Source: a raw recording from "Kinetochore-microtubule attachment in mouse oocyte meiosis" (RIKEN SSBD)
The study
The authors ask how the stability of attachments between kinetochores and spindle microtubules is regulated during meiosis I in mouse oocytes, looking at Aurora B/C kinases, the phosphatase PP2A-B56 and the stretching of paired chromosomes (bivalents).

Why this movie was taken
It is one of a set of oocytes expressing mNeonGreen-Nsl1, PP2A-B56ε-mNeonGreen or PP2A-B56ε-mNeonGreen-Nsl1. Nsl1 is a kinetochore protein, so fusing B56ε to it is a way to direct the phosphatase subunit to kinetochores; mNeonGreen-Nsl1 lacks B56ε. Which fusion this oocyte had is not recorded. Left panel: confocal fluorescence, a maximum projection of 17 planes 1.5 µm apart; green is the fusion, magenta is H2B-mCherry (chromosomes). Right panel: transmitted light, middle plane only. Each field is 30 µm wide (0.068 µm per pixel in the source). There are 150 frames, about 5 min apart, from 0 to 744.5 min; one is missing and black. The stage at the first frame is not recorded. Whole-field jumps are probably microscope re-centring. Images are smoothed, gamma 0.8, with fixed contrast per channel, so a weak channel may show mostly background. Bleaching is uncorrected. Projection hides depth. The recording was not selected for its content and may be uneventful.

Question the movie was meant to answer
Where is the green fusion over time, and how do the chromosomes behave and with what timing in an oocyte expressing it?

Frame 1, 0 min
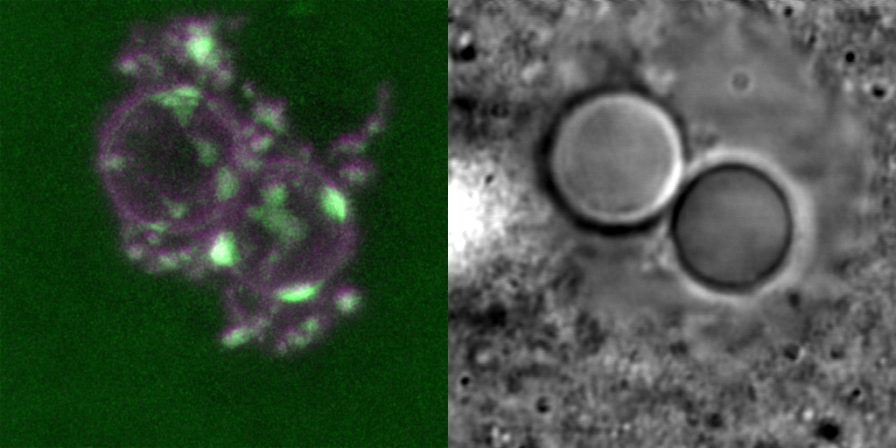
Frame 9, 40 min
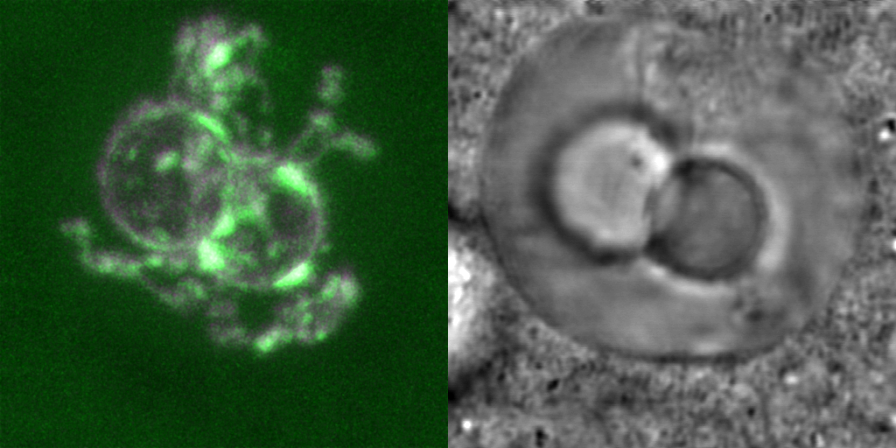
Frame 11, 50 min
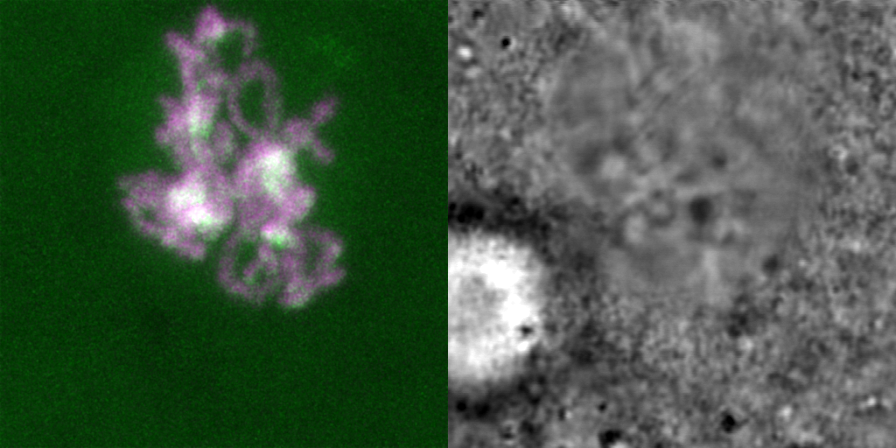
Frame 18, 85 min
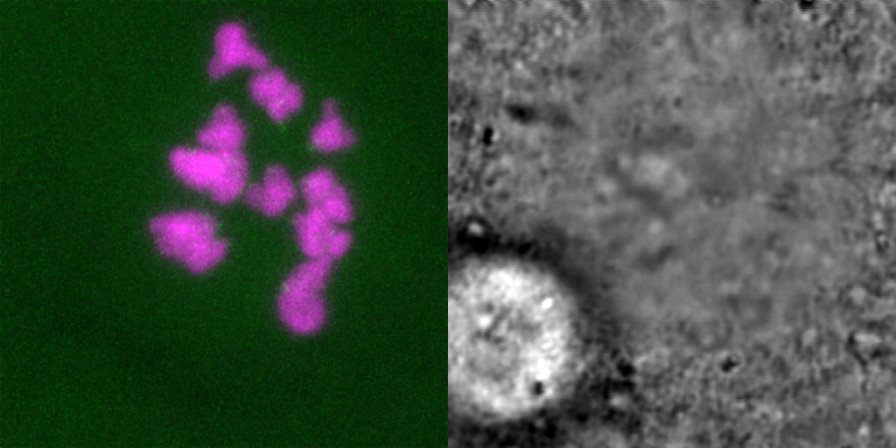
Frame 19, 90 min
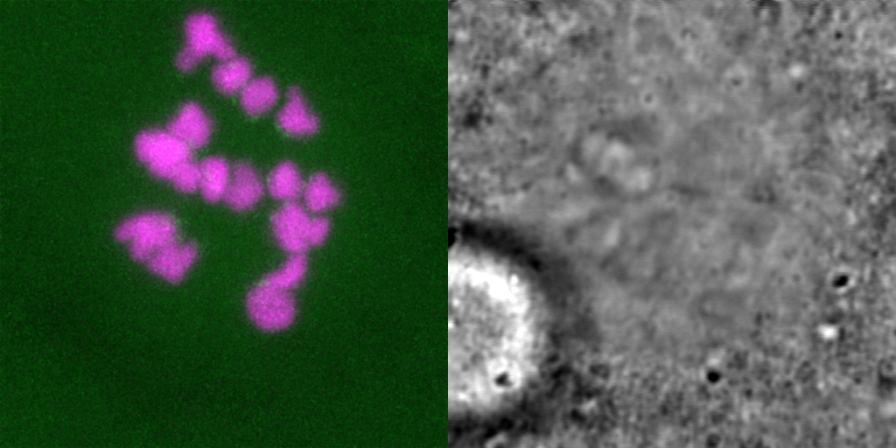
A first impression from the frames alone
Fusion enters the nucleus and coats chromatin before the envelope visibly fails. The frames show the fusion confined to chromatin clumps at 20 min and spread along nucleolar rims and threads by 40 min, while the germinal vesicle outline is still sharp. The notes measure the nucleoplasm rising from 0.8 to 1.3 times the cytoplasmic level by 45 min. The original clumps stay bright, so this looks like added protein rather than redistribution. Inference: regulated import or early pore leakiness at meiotic resumption, together with a brief chromatin-binding state for a kinetochore protein. The background does not predict a pan-chromatin phase.

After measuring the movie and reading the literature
Tagged fusion enters nucleus before it breaks down
In three of four mouse eggs, a fluorescently tagged protein fusion (which one is not recorded) entered the nucleus while the nucleus still looked intact; it coated nearly all the chromatin in two of those three and, in the fourth egg, during collapse, but not in the remaining one.

The cause could not be tested: no oocyte has an inert reporter, the fusion in each is unrecorded, and neither HP1 nor H3S10ph was imaged. One of four oocytes also lacks the chromatin coat.

At first the fusion is dimmer in the nucleoplasm of the germinal vesicle (GV) than in cytoplasm and marks heterochromatin clumps and thin nucleolar rims. Between 30 and 35 min it spreads over nearly all chromatin; non-clump chromatin above local nucleoplasm goes from 5.9 to 27.8 and 33.7, and its correlation with H2B from 0.65 to 0.74. H2B and cytoplasmic green show no matching step. Free nucleoplasm passes cytoplasm at 40 min and reaches 1.43 at 45. By eye the GV rim is sharp and nucleoli round at 35-40 min, nucleoli collapse at 45, and the GV is gone at 50. An automatic rim score did not separate these from later frames, so it is not used. The coat falls by 60 min while H2B stays bright, leaving faint dots.

Entry with GV and nucleolus intact is seen in 3 of 4 oocytes (main, L5, L9), and during collapse in L26. The coat is seen in 3 of 4 (main, L5, L26), with GV and nucleolus intact in 2 of 4. L9 shows entry but chromatin no brighter above local nucleoplasm (8.0 to 4.0), though 15-min sampling could miss a short phase. Coat-before-nucleoplasm order rests on the main movie alone.

Maximum projection, smoothing and display contrast could not make a step in green alone that follows H2B. They do forbid totals, and clumps saturate, so added protein is likely but not proven. An early decline of green (0.37 to 0.19, 0-25 min) is unexplained.

The interpretation is partly supported. Loss of the nuclear barrier before visible breakdown is known, and in fixed mouse GVs incoming proteins gather at heterochromatin (PMC11503394, a check, the nearest paper opened). Leakiness is the simplest account; L9's entry without a coat fits it, while the nucleoplasmic overshoot, strongest in L26, keeps regulated import open. If these are Nsl1 fusions, HP1 binding in interphase and release by Aurora B at M-phase entry could explain clumps, coat and loss; that is inference, and L9 is awkward for it.

What remains new is live timing of a brief coat over nearly all chromatin. The source was judged from its abstract only. An equal-sized inert reporter, an HP1-binding mutant and an Aurora inhibitor would decide.

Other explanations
Regulated import before leakiness: for, in main chromatin signal precedes free nucleoplasm (1 of 4 where resolved), and L26 reaches 2.49x cytoplasm then falls to 1.41; against, a chromatin sink gives the same order, and overshoot can be release from chromatin or exclusion by organelles; about 28%. Redistribution of a dim nuclear pool: for, a maximum projection gives no totals and the black level is unknown; against, nucleoplasm and clumps do not fall at 35-40 min and nucleoplasm then rises; about 8%. Gain, focus, bleed-through, splice: H2B and cytoplasm do not step, green is lost while H2B stays bright; about 2%; (these four with leakiness about 60% and 2% other). For the binding itself: PP2A-B56/Shugoshin route or non-specific stickiness of overexpressed fusion, together about 55%; L9's lack of coat could be a different fusion, lower expression or missed timing.

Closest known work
Nearest: PMC11503394 (opened, passages): fixed mouse GVs; permeability rises before apparent GVBD and cytoplasmic proteins without an NLS enter and gather at karyosphere heterochromatin. Same: entry before visible breakdown and gathering on chromatin. Left as new: live 5-min timing and this cargo's brief coat of nearly all chromatin, lost at breakdown. PMC7028370 (opened, passages): starfish and other species, partial permeabilization to proteins and dextrans to ~70 kDa with intact envelope structure; not mouse, no chromatin coat. PMC11116813 (opened, passages): NSL1/Mis14-HP1 motif, HP1 release by H3S10ph; human cells. PMC5852645 (opened, passages): H3S10ph releases HP1 at mitotic entry. PMC3659288 (opened, passages): Hec1 mostly outside mouse GV, kinetochores only after GVBD. PMC5839545 (opened, passages): Nsl1 in human interphase nucleoplasm. PMC13336412 (opened, passages): MIS12 at mouse-oocyte kinetochores; passages read show no GV-stage coat. PMC2845078 (not available): hMis14-HP1, known here only by citation.

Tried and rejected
Gain, focus, laser step and H2B bleed-through (rejected). Nucleoplasm as chromatin blur: rejected at 45 min (flat with distance); at 40 min mostly (43.6 to 41.2). Coat as mere nucleoplasmic haze: rejected in main, L5, L26, but this is all there is in L9. Earlier statement of 'weak coat' in L9 withdrawn: it used cytoplasm, not local nucleoplasm, as reference. Automatic rim score: failed its post-breakdown control. Excess over cytoplasm as proof of pumping: not accepted, but the organelle-exclusion alternative fails in L9. Added protein as strict proof: not possible with saturation and maximum projection. GV circles placed by hand, imperfect at frames 9-10. Onset at 25 min rejected for 30-35 min.

